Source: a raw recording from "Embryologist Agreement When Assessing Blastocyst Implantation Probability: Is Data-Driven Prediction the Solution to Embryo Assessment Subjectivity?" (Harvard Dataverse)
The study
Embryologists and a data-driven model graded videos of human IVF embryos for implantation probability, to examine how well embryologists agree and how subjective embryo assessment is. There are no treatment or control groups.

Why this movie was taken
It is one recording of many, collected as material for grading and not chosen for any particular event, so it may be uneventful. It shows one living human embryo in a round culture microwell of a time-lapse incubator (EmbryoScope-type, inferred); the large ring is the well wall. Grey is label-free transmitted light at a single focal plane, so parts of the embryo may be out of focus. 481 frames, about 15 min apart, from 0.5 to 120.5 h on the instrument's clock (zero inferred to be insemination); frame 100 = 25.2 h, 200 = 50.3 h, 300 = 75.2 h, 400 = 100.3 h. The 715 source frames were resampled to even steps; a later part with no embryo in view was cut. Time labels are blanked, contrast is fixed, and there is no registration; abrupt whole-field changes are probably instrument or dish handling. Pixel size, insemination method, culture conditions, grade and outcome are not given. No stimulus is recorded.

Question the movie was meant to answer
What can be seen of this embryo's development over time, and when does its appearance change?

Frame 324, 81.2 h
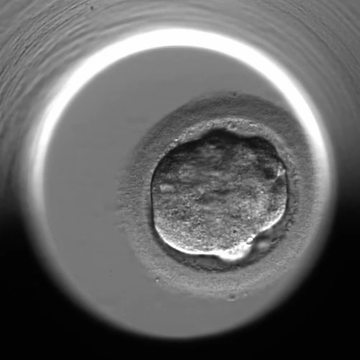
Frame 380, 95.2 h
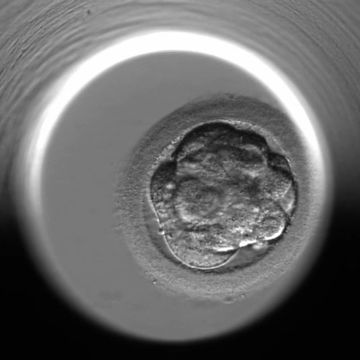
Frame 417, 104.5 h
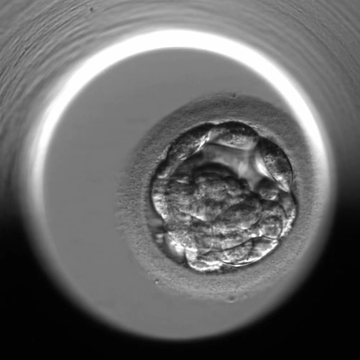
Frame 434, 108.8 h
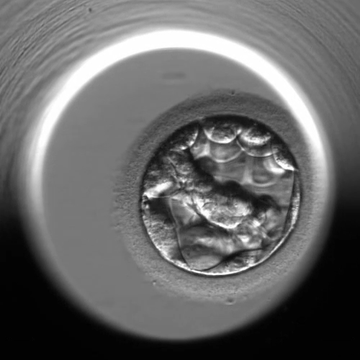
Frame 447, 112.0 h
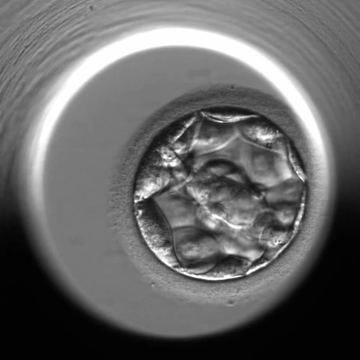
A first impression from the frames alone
The compacted morula loosens, then tightens again just before it cavitates. Seen in frames: at 81.2-86.0 h the mass is smooth and compact. From 87.2 h it breaks into lobes, at 93.0 h rounded cells bulge all round, and by 99.8 h it is smooth and drawn in again with the first clear gaps at the right. The order is compaction, decompaction, recompaction, cavitation. Established: compaction depends on cortical tension and E-cadherin, and dividing cells round up. Inference: a partly synchronous mitotic wave, an adhesion reset that lets cells sort inside from outside, or stress. The second tightening immediately before fluid appears is not explained by a simple one-step compaction model.

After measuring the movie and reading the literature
Packed embryo loosens, then re-tightens, before hollowing
In this human embryo, and in both others whose recordings reached that stage, the tightly packed ball of cells partly loosened and pulled together again before hollowing out, an event already reported in about 60% of human embryos of that stage; why it happens was not tested here.

First, what could not be tested: the cause. These movies have one focal plane, no chromatin or adhesion marker and no countable cells in 3D.

Before it hollows into a blastocyst, a human embryo pulls its cells into a smooth ball. The first reader noticed that this ball loosened and tightened again. The pixels support that in 3 of 3 embryos whose recordings reach the stage, though only two were measured. In the main movie, traced outlines go from lobed at 77 h (solidity 0.956) to convex at 86.25 h (1.000), lobed at 87.75 h (0.973) and 92.0 h (0.962, five clefts), and nearly convex at 99.25-99.75 h (0.991); point-placement error is about 0.005. Tracing was by hand and unblinded, because two automatic tracers failed. The field is steady, and the clefts open in place over successive frames. The data are a single plane, not a projection, so overlap by averaging cannot explain it; an out-of-plane lobe at 86 h cannot be excluded.

Two details of the reading need correcting. The ball was still compacting at 81-84 h. And gaps between cells appear from about 96.75-97.75 h, while the last lobes are still being drawn in, so tightening does not cleanly precede the cavity.

In YXYG_391 outlines go 0.983, 0.966, 0.988 between 76 and 85 h, a modest change, hours before gaps appear. VJEC_1339, by eye, loosens at 101-105 h and again at 112-114 h. UWCH_1281 ends too early. The second tightening was close to cavity onset in only 1 of 3, which argues against a dedicated tightening step.

Why does it loosen? Cells bulge one by one. Of three lobes followed, one looked like a cell dividing, one was ambiguous, and one sank back without visible division. Lobes also last for hours. Rounding and division of outer cells is therefore about even odds as the main cause; loss of adhesion or tension without division is nearly as likely. A collapsing early cavity is unlikely but not excluded.

The record does not mention the event, and the source paper could not be read. The nearest paper opened, PMC9883889, defines decompaction and recompaction in the same kind of recording and counts it in 168 of 281 human morulae, with division associated in only 28.5% of those. It also says the cause is unclear. What is left as new is an outline trace of one embryo. The observation is real, common and already reported; this recording cannot settle its cause.

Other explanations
1. Loss of adhesion or tension without division (about 40%): fits the long-lasting lobes, the top cell that sank back undivided and the low division association in PMC9883889; against it, the left cell's apparent replacement by smaller ones. Untested (no adhesion or tension marker).
2. Re-orientation of a still compact ball (about 3% as the whole story): some turning is likely near 393-394, but clefts open in place over successive frames at 346-350 and 365-368. Other focal planes, the test asked for, are not available.
3. Collapse of an early cavity (about 4%): a clear crescent lines the lower left at 341-357; it grades into granules, which suggests organelle-poor cytoplasm rather than a lumen. Not excluded.
4. Handling stress (about 3%): no shift, focus or brightness step at 346-350. In YXYG_391 the well position changed from frame 319, after loosening began.
5. An adhesion reset that sorts inside from outside cells: untestable here; no lineage data.

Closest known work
Nearest: PMC9883889 (opened; Reprod Biol Endocrinol 2023), human embryos in EmbryoScope. It defines decompaction as independent blastomeres becoming visible after compaction and recompaction as their reintegration. 168/281 morulae (59.8%) showed it, 82.2% of them once and 17.8% repeatedly; 28.5% associated with further division. Mean start of compaction 78.9 h, morula 84.8 h, start of blastulation 95.1 h in fully compacting embryos. Same event and stage. Left as new: only an outline trace of one embryo; no new phenomenon or cause.
PMC6955590 (opened): times compaction and blastocyst formation in human embryos; the passages returned say nothing of decompaction.
PMC2781390 (not opened, abstract only): spindle imaging in compacted 8-cell mouse embryos.
PMC7132200 (not opened, abstract only): Drosophila epithelial cells lower E-cadherin as they round for mitosis; a lead in another system.

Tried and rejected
Two automatic outline tracers locked onto the outer zona or mostly onto the inner zona; their curves, which do not show the cycle reliably, are discarded as invalid, so the shape result rests on hand tracing. Frame difference inside the zona is high at 346-350 and 361-370 but equally high at 394, alternates between frames and does not identify division. VJEC_1339 was not traced because the bright well wall overlaps the embryo. Searches for human compaction mechanics and the Coticchio 2021 paper found no open copy.

